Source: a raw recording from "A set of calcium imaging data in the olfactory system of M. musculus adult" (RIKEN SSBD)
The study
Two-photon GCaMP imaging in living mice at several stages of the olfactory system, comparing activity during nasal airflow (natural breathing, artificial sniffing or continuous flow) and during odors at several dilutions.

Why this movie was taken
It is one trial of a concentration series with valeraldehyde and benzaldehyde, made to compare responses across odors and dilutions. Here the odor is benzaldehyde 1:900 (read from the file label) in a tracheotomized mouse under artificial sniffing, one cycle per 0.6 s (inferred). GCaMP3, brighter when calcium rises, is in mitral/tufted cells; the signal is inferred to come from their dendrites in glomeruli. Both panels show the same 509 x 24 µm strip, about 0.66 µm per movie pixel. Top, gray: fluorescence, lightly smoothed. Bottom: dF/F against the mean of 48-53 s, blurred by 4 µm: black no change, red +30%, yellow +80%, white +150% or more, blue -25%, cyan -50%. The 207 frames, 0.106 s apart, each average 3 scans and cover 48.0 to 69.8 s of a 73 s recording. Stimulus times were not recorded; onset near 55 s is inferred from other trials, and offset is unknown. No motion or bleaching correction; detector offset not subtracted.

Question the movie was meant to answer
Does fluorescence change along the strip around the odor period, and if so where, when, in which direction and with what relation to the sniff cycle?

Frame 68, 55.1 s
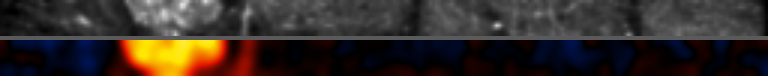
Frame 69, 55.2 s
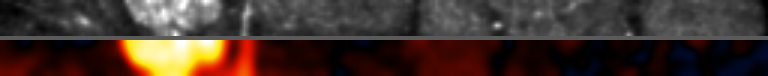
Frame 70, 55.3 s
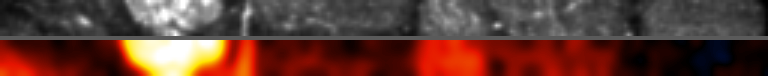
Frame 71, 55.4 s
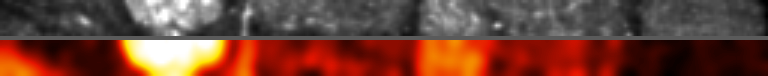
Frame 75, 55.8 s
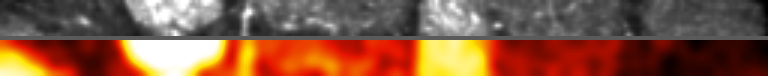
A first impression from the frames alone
At the same odor dose, one glomerulus responds transiently and the other is sustained. Seen: the first glomerulus starts at 55.0 s, saturates the display by 55.3 s, fades after about 56.5 s and is under 10% by 59.6 s. The second stays near 95-125% until about 61 s. Earlier notes report that at 1:8100 the first glomerulus stays on until just after 61 s, so its early loss goes with higher concentration. Established: strong or prolonged odor can adapt sensory neurons (PMC4585128), and bulbar interneurons inhibit mitral/tufted cells. Inference: the earliest and strongest-driven glomerulus shuts itself off, through receptor adaptation, sensory neuron depolarization block, presynaptic inhibition or local inhibition. A code read late in the odor would then rank the glomeruli in the opposite order to one read at onset.

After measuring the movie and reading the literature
Strongly driven glomerulus falls silent during odor
In one mouse, a smell-processing unit that responds first and strongly to benzaldehyde goes silent about five seconds into the strong odor while a neighbor stays active, but keeps responding through the odor when it is ninefold weaker; the cause was not tested.

A glomerulus gathers the axons of sensory neurons sharing one receptor. Here its output side, mitral/tufted dendrites, was imaged in one mouse, one trial per dose. No test of cause was possible.

The observation holds. With benzaldehyde 1:900 the first glomerulus rises at 55.0 s to about +167%, halves by 57.6 s and averages +6% at 59.5-61 s; the other keeps 85% of its peak. The whole profile of the first collapses, in both gray and color panels; motion, clipping, averaging and blur do not explain it. Neighbors are still sniff-modulated, so odor was present. At 1:8100 it keeps 76%.

Valeraldehyde in the same strip supplies the best test. The first glomerulus is sustained at 1:2700 and collapses at 1:300 and 1:100: overall 3 of 3 stronger trials, 0 of 2 weaker. The glomerulus that was sustained for benzaldehyde also collapses for strong valeraldehyde (2 of 2), whereas a third, wide one responds as strongly and holds out (2 of 2). So collapse follows dose and glomerulus-odor pairing. Response strength alone does not predict it: 5 of 8 pairs above +155% collapsed. If file order is trial order, transient and sustained trials alternate, against simple run-down.

The reader's inference needs trimming. The first glomerulus is earliest in all 5 movies but shuts down in 3, and late order is not the reverse of early order; it drops to last while the rest keep their leader.

Mechanism is inferred. I favor sensory-neuron adaptation or silencing (about 60%). In valeraldehyde 1:300 the silent glomerulus regains a strong sniff-locked signal from 64.5 s, after inferred odor end, in every pixel, as overdriven sensory neurons might when residual odor declines. Against this, the return is clear in only 1 of 3 collapse trials: weak and less secure at 1:100, absent for benzaldehyde 1:900. Inhibition remains possible (about 25%), since bulb circuits contribute to adaptation.

The source paper could not be found; the file name suggests its Figure 6/S6 may show these traces. The nearest paper opened, PMC4585128, reports peripheral habituation after prolonged odor and describes Lecoq 2009, which I could not open, as showing fast peripheral adaptation at high concentration. What is left is a within-field contrast between neighboring glomeruli, and one clear delayed return. Decisive next step: randomized repeats with an odor sensor, imaging sensory terminals and mitral/tufted dendrites of the same glomerulus.

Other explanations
1. Local, lateral or presynaptic inhibition, about 25% as main cause. For: bulb circuits contribute to mitral/tufted adaptation (PMC8474650); ionotropic blockers reduce adaptation of glutamate signal (PMC8578712). Against: no clear negative overshoot in G1 while silent; it recovers in Val 1:300 while G2 is still about +48%; GABA-B block did not change inhalation-linked dynamics. Not excluded.
2. Silencing within mitral/tufted dendrites, about 7%: not separable here.
3. 'The earliest glomerulus shuts itself off': fails as a rule. G1 is earliest in 5 of 5 movies but collapses in 3. G2 and G3 start together at Val 1:300 and 1:100, yet only G3 collapses. G1's onset is earlier in its 3 collapse trials (54.98-55.20 s) than in its 2 sustained ones (55.30-55.41 s); G3's onsets overlap.
4. Trial order, about 5%. Field shift is monotonic with file number (0,-2,-4,-5,-8 px), suggesting acquisition order; G1 is then transient, sustained, transient, transient, sustained. Simple run-down fails; carry-over within each descending series is not excluded.
5. Focus, motion, clipping, bleaching, about 2%: contradicted by checks.
6. Early end of odor delivery, about 1%: contradicted by sniff-modulated neighbors in the same frames.

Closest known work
Nearest opened: PMC4585128 (passages). Same: GCaMP in mitral/tufted and other excitatory cells, glomerular habituation, peripheral cause. Differs: tested after a 30 s odor at moderate concentration, habituation relatively uniform across glomeruli. Left as new: a dose-linked, glomerulus-specific collapse within one odor beside a sustained neighbor.
PMC6666444 (Lecoq 2009, 'Peripheral adaptation codes for high odor concentration in glomeruli'): probably closest of all, not open, known only by title and citing text: fast peripheral adaptation at high concentration, anesthetized rat, local field potentials. It may remove most of the novelty.
PMC8474650 (passages): bulb contribution to adaptation, repeated pulses; 28/500 output glomeruli had on and off responses.
PMC11908152 (passages): non-monotonic mitral/tufted dose responses, said not to be rapid adaptation.
PMC8578712 (passages): adapting and tonic glutamate input under artificial inhalation.
PMC7198493 (passages): OMP-lacking sensory neurons silenced by sustained depolarization; mechanism lead only.
PMC12236928 (passages): earlier glomeruli suppress mitral/tufted cells of later ones; opposite direction to G1's loss.

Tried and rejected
Raw inverted-gray dF/F was inflated by an unknown black level and color dF/F clips at +150%, so gray was rescaled to unclipped color pixels; late values agree with color alone. Peak size as a measure of drive was rejected: G1 peaks are 1.5-1.7 at all doses. Loss of sniff ripple as proof of silent sensory neurons was rejected: it also follows ordinary offset. Strict rank reversal was rejected. Dose-ordered return time was dropped. 'Rebound' times of 62.07 s in a check are decay tails or persistent activity at the search start, not returns. G1 patch correlation (down to 0.76 in Val 1:100) was not used as a focus test because the response pattern changes it, so a small focus change in that movie is not excluded.

